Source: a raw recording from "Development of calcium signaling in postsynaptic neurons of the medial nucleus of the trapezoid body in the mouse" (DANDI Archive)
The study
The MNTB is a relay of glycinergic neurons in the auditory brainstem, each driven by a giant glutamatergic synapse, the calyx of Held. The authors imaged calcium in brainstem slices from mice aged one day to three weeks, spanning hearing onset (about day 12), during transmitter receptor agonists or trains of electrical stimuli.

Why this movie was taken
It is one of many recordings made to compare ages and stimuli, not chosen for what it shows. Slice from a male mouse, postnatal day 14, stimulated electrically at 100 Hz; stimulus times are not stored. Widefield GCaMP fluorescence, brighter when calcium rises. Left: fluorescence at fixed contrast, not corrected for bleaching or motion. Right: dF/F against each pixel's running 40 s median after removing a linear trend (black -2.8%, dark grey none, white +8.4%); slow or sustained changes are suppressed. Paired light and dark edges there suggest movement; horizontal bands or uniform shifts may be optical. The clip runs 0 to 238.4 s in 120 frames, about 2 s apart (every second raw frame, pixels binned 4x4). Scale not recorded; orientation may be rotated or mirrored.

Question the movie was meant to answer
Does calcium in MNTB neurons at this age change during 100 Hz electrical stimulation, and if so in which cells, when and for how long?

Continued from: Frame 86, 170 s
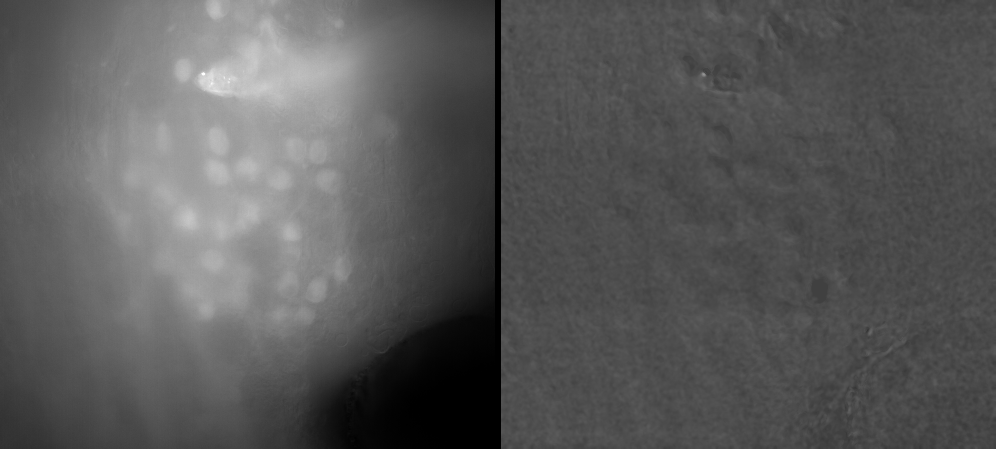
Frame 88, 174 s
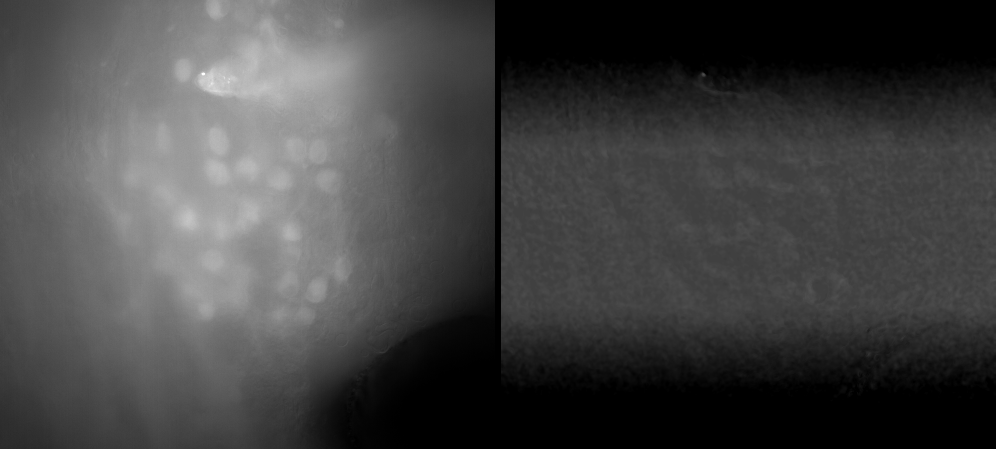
The second marginal neuron continues its slow calcium rise through 174 s, to between 9 and 10% above the adjacent tissue in raw fluorescence. It has gained more than half of its original contrast in about 24 s, far more slowly than the response to the train, which reached its peak in about 6 s. No other soma brightens as a whole cell at 172 s, or in the central strip where dF/F can still be judged at 174 s.

In dF/F this soma stays dark at 172 s and then shows a faint lighter rim around a dimmer centre. The change of sign is what a rising cell should do as it overtakes its own running baseline. The rim may come from a small displacement, since raw glow rises in the centre as well as at the edge, so there is no sign that the nucleus is left out.

The two flanking dark bands return within one 2 s step across neurons and empty background alike, so they are again optical and could hide a small response beneath them.

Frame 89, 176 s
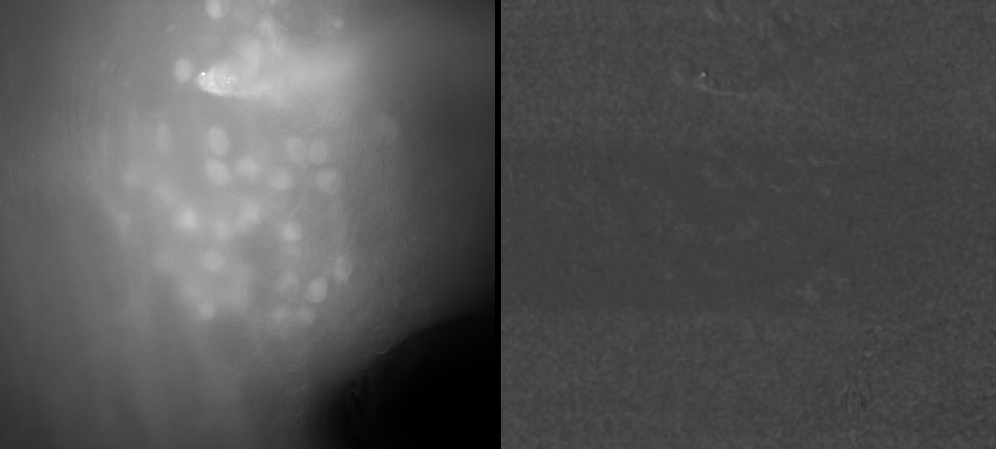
The second marginal neuron holds its raised calcium at 176 s while the rest of the nucleus rests. Its raw glow stays at about 9.6% above the adjacent tissue, the level of 174 s. The lighter ring in dF/F has given way to a patch, but that reflects the cell crossing its running baseline plus slight movement; the raw rise itself does not falter.

Refocusing is a weak explanation for it. Other somata close by do not brighten comparably, and the same cell stayed near 6% at every slice position during the first 86 s. A calcium rise confined to one of the most heavily loaded neurons is likelier, though slow movement of indicator or a change in its shape cannot be excluded.

The dark bands lift within one 2 s step, and the somata near the field edges that they covered show no whole-cell rise beneath. A load as large and slow to clear as the earlier marginal one would still be visible. Several central somata and the brightest structure carry thin light edges on roughly the same flank, which fits a small shared displacement. There is still no sign of a second effective train.

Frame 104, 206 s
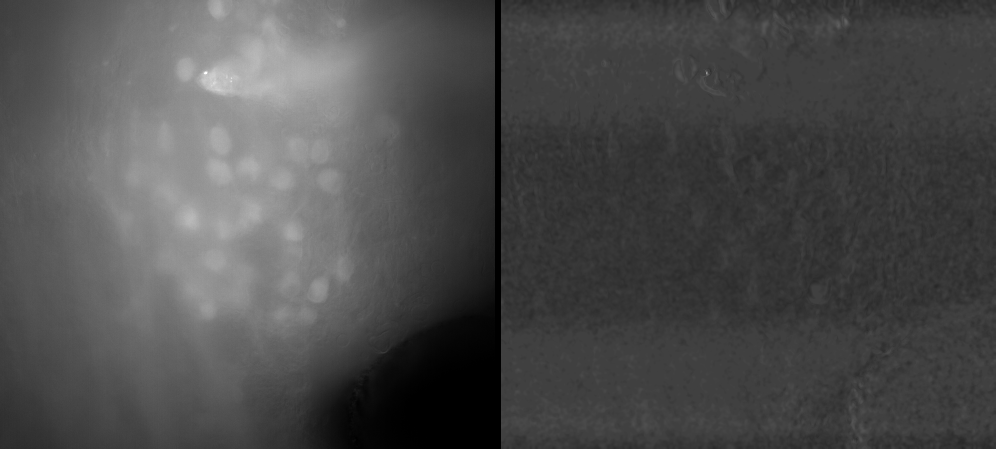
One marginal neuron reaches a high, sustained calcium level while the rest of the nucleus stays quiet through 206 s. The second marginal responder climbs from about 9.6% above the adjacent tissue at 176 s to 11% by 184 s, then holds near that level to 206 s. That contrast is close to what it showed near the peak of the train response, but this time nothing clears it.

In dF/F the soma is faintly lighter as a whole at 180–186 s and then fades by 192–196 s. The fading is the running baseline catching up with a maintained rise, not recovery. None of its former partners follows, so a second train is unlikely. Sustained firing could do this, but so could injury: in other neurons, excessive glutamate-driven calcium entry can end in delayed calcium deregulation (PMC9313431), and slices of neonatal cortex contain calcium-loaded neurons that no longer join evoked activity (PMC11232372). Whether the earlier load caused this is a guess.

Dark flanks on other somata and ridges along the tissue border show that the slice still moves slightly. Field-wide bands at 200 and 206 s cross cells and background, so they are optical.

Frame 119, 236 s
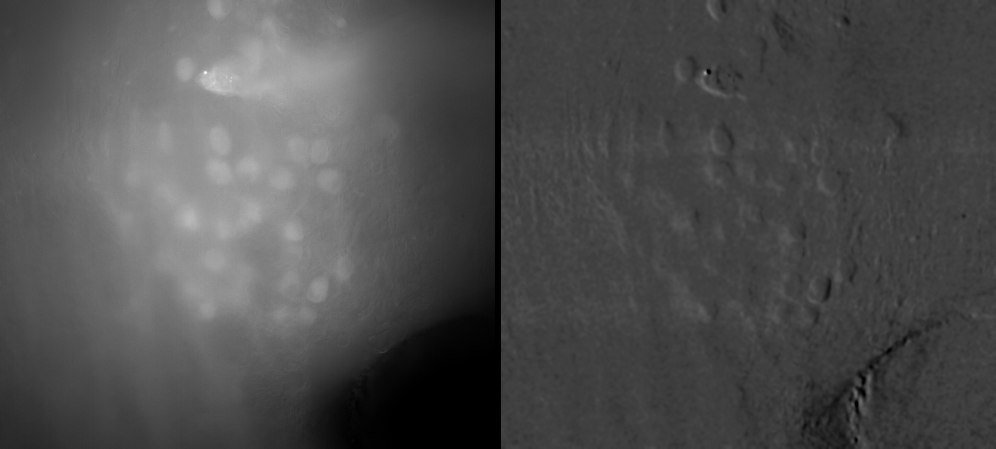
The principal neurons show no second network response by 236 s, but the second marginal neuron stays loaded. Its raw glow remains about 10% above the adjacent tissue, against 6% before 150 s, easing only slightly from its highest level near 192 s. Its flat dF/F by 232 s means that the running baseline has absorbed the change, not that calcium has returned to rest.

The slice position now resembles that of the first 40 s, and at that earlier time the same cell was much dimmer relative to its surroundings while other somata looked much as they do now. Movement or refocus therefore explains the one-sided edges in dF/F, but not the raised glow. Firing that outlasts the train by over a minute, membrane leak or failed clearance remain possible.

The slice shifts again: the tissue border darkens strongly at 236 s as somata and fibre-like tissue gain paired edges together. The dark bands at 216 s are optical.

Overall, calcium rose through the nucleus in one transient, from about 90 s, which the marginal neurons finished clearing by about 110 s. It probably reflects the train, though without stimulus times that link is unproven. One of its strongest responders later loaded alone.

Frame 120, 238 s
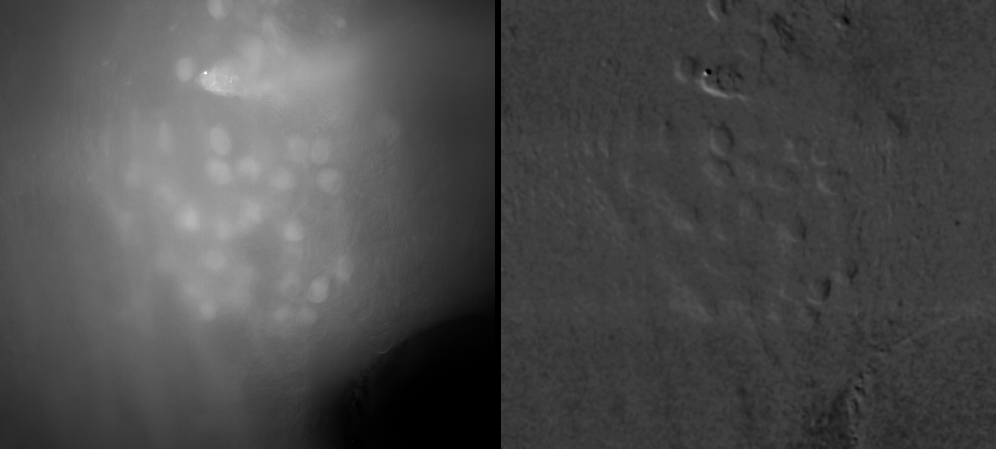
The recording ends with most principal neurons at rest and one still loaded with calcium. The second marginal neuron, a strong responder to the presumed train, remains about 10% above the adjacent tissue in raw fluorescence, so its later rise has lasted well over a minute and is hardly reversed. The other three strong responders are back near their earlier contrast, so a large load did not inevitably lead to this. It may be a sign of lasting calcium dysregulation in that neuron, but no marker of damage was recorded, and ongoing firing could look the same.

No other soma brightens as a whole at 238 s. The faint light patches in the deeper somata at 236 s weaken or shrink to one-sided edges instead of building, so they look more like displacement or refocusing than the start of a second network load, though a small, brief event cannot be excluded.

The slice is still moving, and not as one rigid piece: the dark line along the tissue border mostly disappears within 2 s, while the somata near it keep a dark flank. Whether the neurons could respond again was not visibly tested.

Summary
Each MNTB principal neuron is normally driven by one calyx of Held. From other work, glutamate from the calyx makes the neuron fire, calcium enters through voltage-gated channels and NMDA receptors, and pumps, exchangers and mitochondria then remove it.

Until 88 s the principal neurons showed no clear whole-cell calcium rise; flanks and bands came from slice drift and optical changes. Within one 2 s step, at 90 s, the whole nucleus brightened by about 2–5%. By 94 s four neurons near the tissue border had reached about 10–14% and deeper ones 5–8%, while an angular flank cell held a plateau near 4%. At 96 s all fell together. Deep somata lost most of their rise at once, whereas marginal cells decayed over about 10 s and were back at rest by 112 s. This fits influx outpacing clearance for about 6 s, then stopping. One of the four marginal neurons later brightened alone: from about 150 s it rose over some 35 s, from 6% to 11% above adjacent tissue, and stayed near 10% to the end. The running baseline hid most of this in dF/F.

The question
Partly answered. Calcium does rise in MNTB neurons at this age, in one nucleus-wide transient: onset between 88 and 90 s, peak at 94 s, abrupt fall at 96 s, and a marginal tail to about 106–110 s. The 90–102 s frames are the best evidence, because whole cell bodies brighten and fade while the slice is nearly still. Shared onset and offset make the 100 Hz train the likely cause, but unknown stimulus times leave that unproven, and synaptic and direct excitation cannot be separated. Sampling every 2 s, bands and movement could hide small events. The later rise in one neuron is a separate, slower process.

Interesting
1. One strong responder reloads with calcium about a minute after the transient and hardly recovers. The same cell was dimmer earlier at similar slice positions and its neighbours did not follow, so refocusing is unlikely. It may be delayed calcium deregulation (known from glutamate-overloaded neurons, PMC9313431), slice injury, or persistent firing. The rise is clear, its cause uncertain and it is one cell. Patch recording, a death marker and unstimulated controls would distinguish these.

2. Neurons near the tissue border load most and clear last. They may keep better inputs, be excited directly (the dark rounded area could be bare bath or an electrode's shadow), buffer calcium differently, or lie in sharper focus. The pattern is clear, its cause uncertain. Repeating trains with glutamate receptor blockers, a moved electrode and refocusing would separate these.

3. The angular cell beside the nucleus, dim at rest, reaches its plateau by 90 s while marginal neurons climb until 94 s. It could be another neuron type, a glial cell, or a cell whose firing fails early; sampling every 2 s limits the timing. Faster imaging, then patch filling or immunostaining, could test this.

